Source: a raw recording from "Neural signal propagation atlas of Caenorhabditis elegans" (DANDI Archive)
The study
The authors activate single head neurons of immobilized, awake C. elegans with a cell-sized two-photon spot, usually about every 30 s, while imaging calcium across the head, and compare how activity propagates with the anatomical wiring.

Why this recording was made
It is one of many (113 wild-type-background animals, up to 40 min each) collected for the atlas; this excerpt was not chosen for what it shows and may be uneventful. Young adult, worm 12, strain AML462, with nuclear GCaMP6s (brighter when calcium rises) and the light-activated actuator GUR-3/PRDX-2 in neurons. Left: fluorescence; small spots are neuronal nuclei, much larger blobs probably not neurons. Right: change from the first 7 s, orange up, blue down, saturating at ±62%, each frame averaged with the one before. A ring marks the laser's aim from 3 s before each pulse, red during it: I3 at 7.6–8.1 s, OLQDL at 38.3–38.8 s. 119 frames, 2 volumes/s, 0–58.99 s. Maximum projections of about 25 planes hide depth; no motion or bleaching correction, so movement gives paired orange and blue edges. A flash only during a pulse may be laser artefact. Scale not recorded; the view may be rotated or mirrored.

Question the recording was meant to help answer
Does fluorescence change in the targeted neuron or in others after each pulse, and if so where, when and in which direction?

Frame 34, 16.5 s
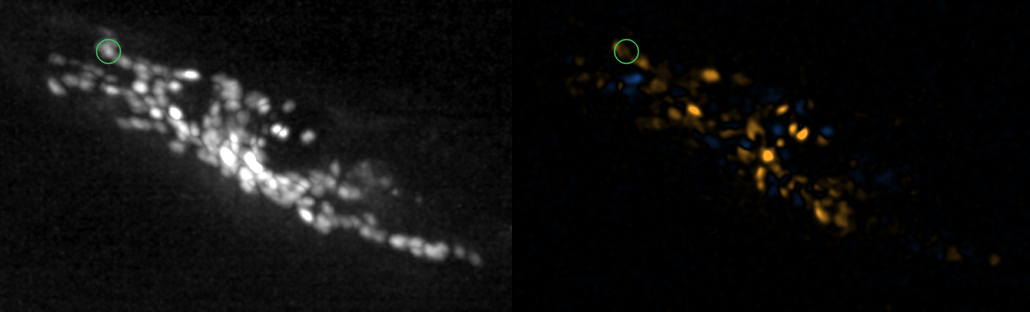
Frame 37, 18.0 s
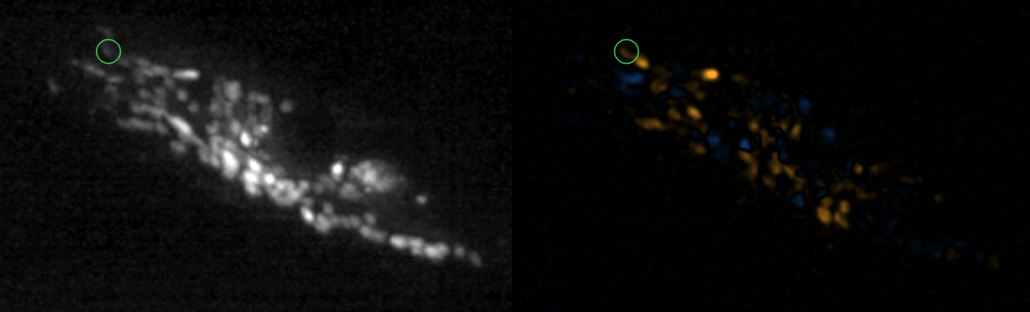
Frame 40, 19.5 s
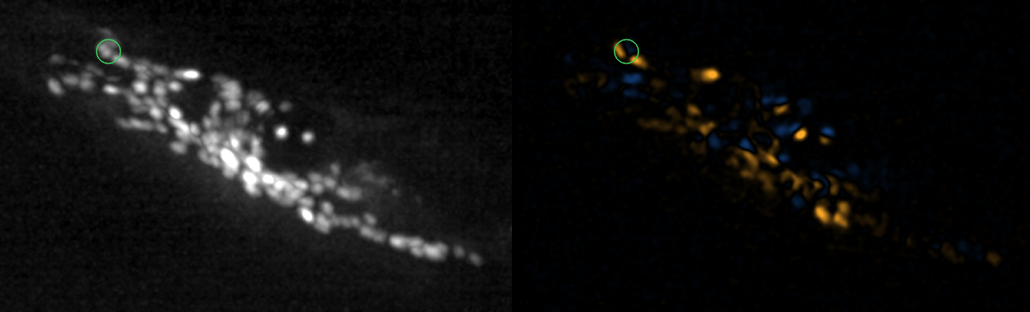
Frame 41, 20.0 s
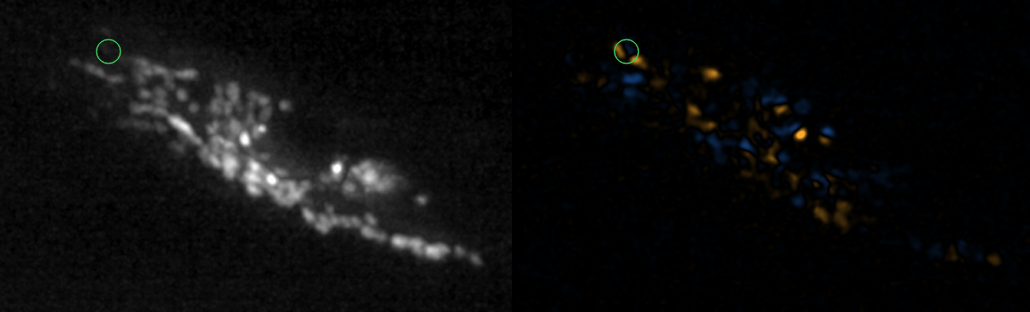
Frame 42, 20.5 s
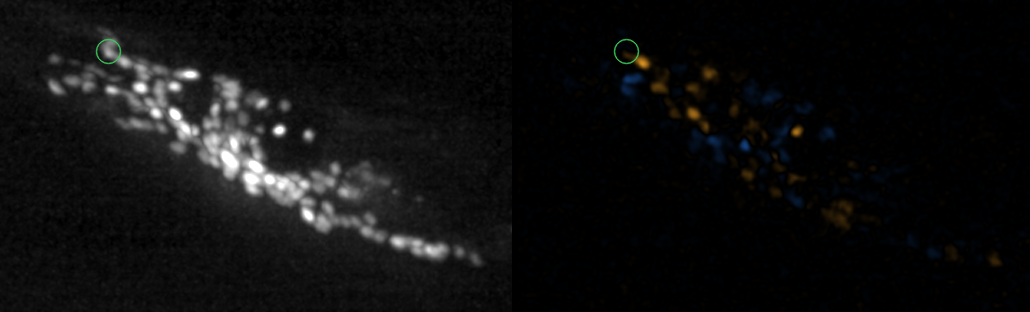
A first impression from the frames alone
Delayed, isolated calcium transient beside a silent target. Seen: the neuron is near baseline until about 15.5 s, rises from 16.0 s, reaches about double by 22.5-23.5 s and returns to baseline by 32.5 s. It does so in both scan directions and through settled and moving periods, while I3 stays close to baseline. Known: a rise and fall over many seconds suits nuclear GCaMP6s. Inference: a lag of about eight seconds after I3's pulse could mean slow (for example peptidergic) recruitment within the pharyngeal system, or coincidence. OLQDL's pulse is not followed by an obvious repeat in the frames shown.

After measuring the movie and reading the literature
One neuron beside an unresponsive target lights up
After one laser pulse aimed at a worm neuron that did not detectably respond, its nearest neighbour slowly brightened to nearly twice its starting level and then dimmed, but this single event cannot show whether stray light, signalling or chance caused it.

What cannot be decided comes first. The excerpt holds one I3 pulse, and none of the five other movies targets I3. Whether I3's pulse caused the event needs repeats, depth and a stimulus-free record, none available here.

The event itself is real. In linearised counts from one scan direction, the nucleus nearest the I3 aim point was steady at 28.5 ± 2.9, averaged 55 at 20.5-23.5 s and was back at 28 by 32.5-36.5 s. Excluding the drawn ring changes nothing and nothing saturates. It ranked first of 78 nuclei for rise and fall.

Could the processing have made it? Frame averaging affects only the dF/F panel, which I did not use. Depth projection is a concern: the cell shares focus or pumping jitter with its neighbours, and in the other scan direction it is nearly out of view, where distant nuclei peak at the same time. A regression on nine other nuclei leaves +16 counts on average, against a residual SD of 3, so movement alone is unlikely but not impossible. Excerpting hides how often this cell is active.

Several measurements go against the first reading. The eight-second lag is uncertain: fits allow onset 2.5-8.0 s after the pulse. The cell does not settle at baseline but falls to about 0.57 of it. I3's change is 6%, undetectable, while a small lobe inside the ring rises.

Five responding targets in four other movies give a yardstick: best-fit onset 0-3.5 s, half-rise 2.6-7.0 s. The neighbour's onset overlaps theirs, but its half-rise, 8.6-9.5 s, is later than all five. Stray excitation therefore fits location and size better than speed.

Coincidence was my first choice; counting lowered it. Outside one movie with heavy movement, 6 of 13 non-target events began within 8 s of a pulse, against about 3.5 expected by time alone, with non-independent events. Most pulse-free events belong to one burst in one worm. I put stray excitation at 40%, coincidence 35%, recruitment by I3 18% and movement 7%. These are judgements, and the first two are not separated.

Passages I read in the source paper do not mention this trial. Its inclusion rule requires a target response, so the trial was probably left out (inference). The authors warn that isolated activity can look like a response without passing their tests. The cell is unidentified, so 'pharyngeal' is unsupported. What remains new is a single undocumented event of a kind the paper already anticipates.

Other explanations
1. Coincidence with ongoing activity: about 35%, lowered from my first draft after a count. For: pulse-free slow rises exist; 5 nuclei in rec_16073396 rose 1.8-2.3 fold from 32.5-34.5 s, before the 40.3 s pulse. The cell also declines later with no event. Against: those 5 are one shared burst. In the 5 movies excluding rec_16073200, the detector found 16 events, 9 with onset 0-8 s after a pulse and 7 outside. Removing 3 at or within 10 px of a target leaves 6 in and 7 out; the two 8 s windows are about 27% of the time, so about 3.5 of 13 expected (inference; events are not independent, some main-movie ones are movement). No isolated pulse-free event was as large as this one; the nearest is 1.64 fold, in one scan direction, in the main movie. A borderline case, rec_16073464 (237,293), was timed before the pulse after smoothing but at 8.0-8.5 s without.
2. Slow recruitment by I3, synaptic or peptidergic (first reader's idea): about 18%. For: order, proximity, half-rise slower than direct targets. Against: no detectable I3 response; neuron unidentified, so pharyngeal membership unknown; 1 event; slowness does not single out peptides, since the paper finds similar timescales for unc-31-dependent pairs.
3. Focus or pumping movement alone: about 7%. For: shared jitter; single-depth view; odd-frame events. Against: regression on 9 other nuclei leaves the event. Out-of-focus movement specific to this nucleus cannot be excluded.

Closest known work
Nearest: PMC10632145 (opened, keyword passages). Same dataset and method; already reports variable responses, response-like activity failing statistics, and mostly unaffected neighbours. Left as new: only this one undocumented event beside a target with no detectable response.
PMC11228852, TWISP (opened, keyword passages): same reagents; says soma illumination helps avoid neighbours. No I3 trial in the passages seen.
PMC12087990, I3 salt sensing (opened, keyword passages): I3's responses to salts, maintained in unc-13 and unc-31; concerns I3's input, not what it drives.
PMC7615469, neuropeptide connectome (abstract in search only, not opened): predicts extensive wireless signalling.

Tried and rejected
Registration drift: under 1 px. Shared jitter: real, does not remove the event. Ring overlay: ring-free measurement identical. Saturation: maximum 78 of 102. dF/F panel for timing: not used, as averaging adjacent frames mixes scan directions. Pulse-locking count: run; it weakened coincidence, my earlier lead. rec_16073200 left out of that count: 29 events and up to 2.4 px movement, so its changes may be displacement; 25 of its 29 events fell outside the pulse windows, which would favour coincidence if they are neuronal. Withdrawn: my earlier wording that fitting shrinks the lag to 4-5.5 s; the range is 2.5-8.0 s. Positive control: the detector recovered target responses in rec_16073200, rec_16073396 and rec_16073340 but not the IL1DL target in rec_16073464 or that movie's second target, whose rises are visible, so its counts are lower bounds.

